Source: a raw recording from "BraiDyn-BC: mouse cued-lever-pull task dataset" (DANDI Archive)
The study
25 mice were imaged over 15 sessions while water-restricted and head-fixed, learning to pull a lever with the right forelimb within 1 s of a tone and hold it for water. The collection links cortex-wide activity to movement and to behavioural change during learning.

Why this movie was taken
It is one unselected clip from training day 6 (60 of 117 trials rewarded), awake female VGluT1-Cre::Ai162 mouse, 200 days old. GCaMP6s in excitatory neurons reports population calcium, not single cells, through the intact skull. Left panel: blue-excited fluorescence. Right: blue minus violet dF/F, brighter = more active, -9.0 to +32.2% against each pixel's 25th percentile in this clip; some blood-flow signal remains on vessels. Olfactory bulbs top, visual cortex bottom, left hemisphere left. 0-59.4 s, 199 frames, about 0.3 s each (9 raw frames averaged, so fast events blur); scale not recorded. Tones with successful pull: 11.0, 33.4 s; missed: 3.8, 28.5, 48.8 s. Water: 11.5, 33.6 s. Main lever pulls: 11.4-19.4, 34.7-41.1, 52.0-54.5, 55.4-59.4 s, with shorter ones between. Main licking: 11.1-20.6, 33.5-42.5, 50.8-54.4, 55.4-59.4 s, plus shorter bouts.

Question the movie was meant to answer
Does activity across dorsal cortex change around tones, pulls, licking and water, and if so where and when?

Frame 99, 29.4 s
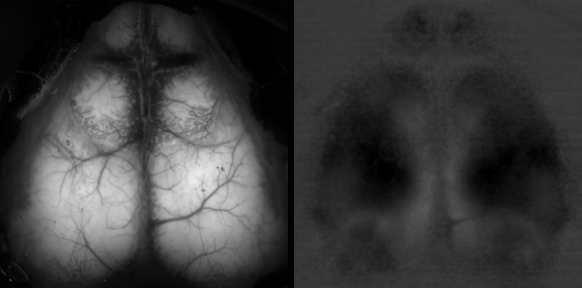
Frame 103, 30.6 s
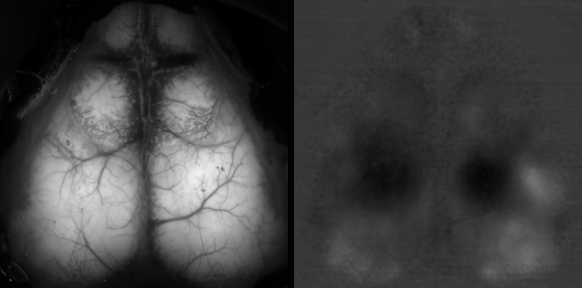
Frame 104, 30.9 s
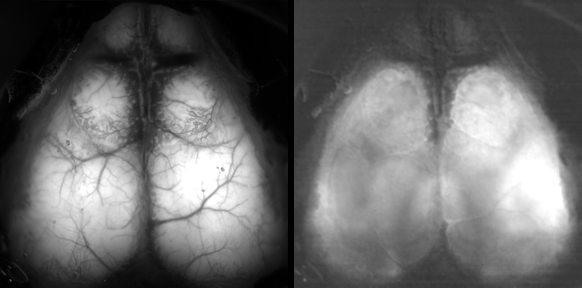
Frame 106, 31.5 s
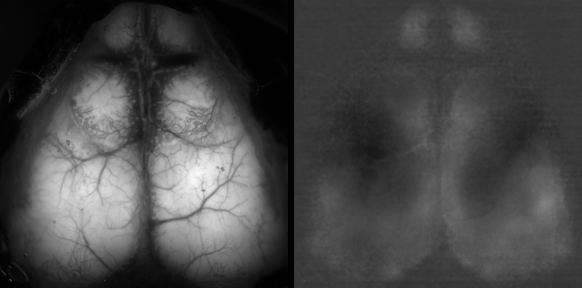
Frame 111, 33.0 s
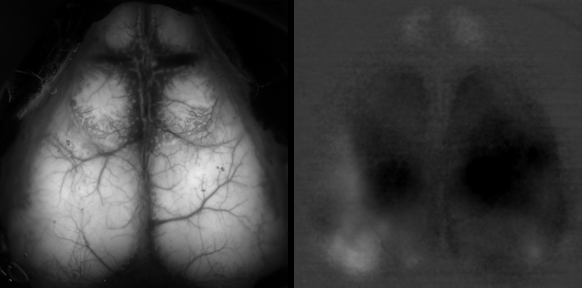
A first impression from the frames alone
A focal hot spot becomes a cortex-wide surge within one frame, and its site anticipates where the surge peaks. Seen: at 30.6 s a small right lateral focus has no left partner; at 30.9 s nearly all dorsal cortex is up and that territory is strongest; at 31.5 s its posterior core is among the last raised. The other pairs look similar with different seeds: both lateral and medial frontal foci (22.8 to 23.1 s), left visual and lateral strip (33.0 to 33.3 s), and right-biased lateral foci (44.7 to 45.0 s, although visual cortex was also high and gained little). Inference: the surge may be a shared arousal or movement drive multiplied onto whichever area is already excitable, or local firing may recruit the rest. A global vascular or light change would not follow changing seeds. Known: some GCaMP6 lines show interictal-like events, so a focal start with a fast spread should also be checked against that alternative; the varied seeds and lick timing make it less likely.

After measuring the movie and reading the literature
Brain-wide surges ride on existing activity patterns
Just before bursts of activity across a mouse's cortex, the map of bright and dim areas already resembles the burst to come (53 of 56 bursts in six clips), but once the ordinary persistence of activity from frame to frame is removed the resemblance is no better than chance (26 of 56), so there is no good evidence that a bright patch starts or shapes the burst.

What could not be tested comes first: these frames average 0.3 s, so neither the order of onset nor the cause can be read. That needs the 30 Hz frames, face video and field potentials.

Mouse cortex sometimes lights up almost all at once. The first reader noticed a small bright patch just before, which is brightest again at the peak, and suggested an excitable site or a seed.

The picture is real. At 30.6 s a right lateral patch stood at +7.6% while its mirror point was at -2.7%; one frame later they read 32% (clipped) and 16%, with nearly all cortex raised. Uncorrected blue fluorescence agrees, and the image does not shift.

The prediction also holds at face value. In 53 of 56 surges from six clips and four mice, the pre-surge map resembled its own surge. But calcium maps resemble the previous one anyway: ordinary neighbouring frames match better (0.79 against 0.40 in this clip). After subtracting the carry-over fitted to ordinary frames, 26 of 56 are positive, as by chance (p=0.49). This depends on that value. At a fixed 65% a small excess remains (33 of 56, p=0.007), and at 50% a larger one. The fit includes persisting activity, so it may over-correct; a weak local boost is not excluded. Simulated strong gain would have shown.

The one-sided patch is not general. It preceded 6 of 8 surges here (p=0.005), but 7 of 48 in the other clips, fewer than by shifted times. In three of four named events the already bright area gained less than the rest; at 22.8 s it gained more, and the right patch at 30.6 s out-gained its mirror point.

Surges do go with behaviour. A lick bout began near 88% of them here against 24% for shifted times, 75-100% in the other licking task clips, and 31% against 8% at rest. Most rest surges had no lick. A movement or arousal drive added to ongoing patterns is my inference. The nearest known result is the additive rule for visual responses, PMC6510533; what is left as new is only its fit to such surges.

Two rivals stay open. Averaging could turn a leading edge into 'focus, then global'; shifting foci with spread in about 100 ms are known under anaesthesia (PMC7835516). This mouse's surges are also sharper than those of the other three mice. Interictal-like events occur in other GCaMP6 lines; the authors report none, and varied maps and lick timing speak against them without settling it.

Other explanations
1. Leading edge within a bin: the surge starts locally <0.3 s earlier. About 15%; not testable at 0.3 s. FOR: the newest change (t-1 minus t-2) weakly predicts the increment in main (r=0.26, p=0.002) and rest (0.20, p=0.047). AGAINST: not in the other four clips (p=0.20-0.56).
2. The hot spot multiplies or recruits the surge. About 7%. FOR: main-clip foci precede 6 of 8 surges (p=0.005); excess at fixed carry-over 0.65. AGAINST: no excess at fitted carry-over; 7 of 48 in the other clips; 25 of 33 focal frames in main and 56 of 56 in mouse 109 were not followed by a surge within 0.6 s.
3. Interictal-like events. About 6%, for the sharpest surges. FOR: mouse 127 has peaks of 10-24% prominence and half-width 0.46-0.73 s in its three clips; mice 109 and 73 have none above 10% under 0.8 s, mouse 99 one. AGAINST: authors report none (Fig. S2); varied maps, e.g. rest 27.0 s visual-dominant and 31.5 s visual-sparing; lick timing. Bin and dye limit width, so it cannot decide.
4. Blood flow, light or motion artefact. About 2%.

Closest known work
Nearest: PMC6510533 (opened, passages). Ongoing bilateral activity and visually evoked responses add linearly in mouse cortex, including Vglut1-Cre;Ai95. Same: an event adds to a standing pattern. Differs: visual stimulus, not spontaneous or lick-related surges. Left as new: only that the same additive description fits these surges.
PMC7835516 (opened, passages): isoflurane bursts in rats start at shifting foci and cross cortex typically within 100 ms. Differs: anaesthesia, fast imaging, onsets measured.
PMC5604087 (opened, passages): interictal-like events in GCaMP6 lines, >10% dF/F, nearly always bilaterally symmetric; Slc17a7-Cre;Ai95 0/7. Differs: VGluT1-Cre::Ai162 not seen in the passages read.
PMC9671502 (opened, passages): widefield activity predicts lever pulls seconds ahead; not where a surge peaks.
PMC5550430 (abstract only): induced focal seizures and interictal events start as standing waves in V1 and propagate.

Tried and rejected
Drift, repeated frames, subtraction artefact: not supported. Clipping: real, handled with blue. Averaging: nine raw frames per bin can turn a travelling or leading edge into 'focus then global', and dye decay alone makes successive maps alike; both could produce the seen sequence. The clip's 25th-percentile baseline sets offsets but cannot create a one-frame surge. Gain test per clip at fixed 0.65: p=0.21, 0.07, 0.10, 0.37, 0.66, and 0.04 in the 4-surge clip of mouse 73; pooled p=0.007, so my first 'no effect' reading was too strong at that value and now rests on fitted carry-over. In the full increment the match is negative (pooled r=-0.16), expected from decay and not counted as evidence. Left-right asymmetry after 0.65: p=0.05-0.42 in all clips (blue panel). 'Posterior core last raised' checked at the focus only: 5.3 vs mean 2.3% at 31.5 s, as expected from a higher peak. Many tests, not corrected for number.

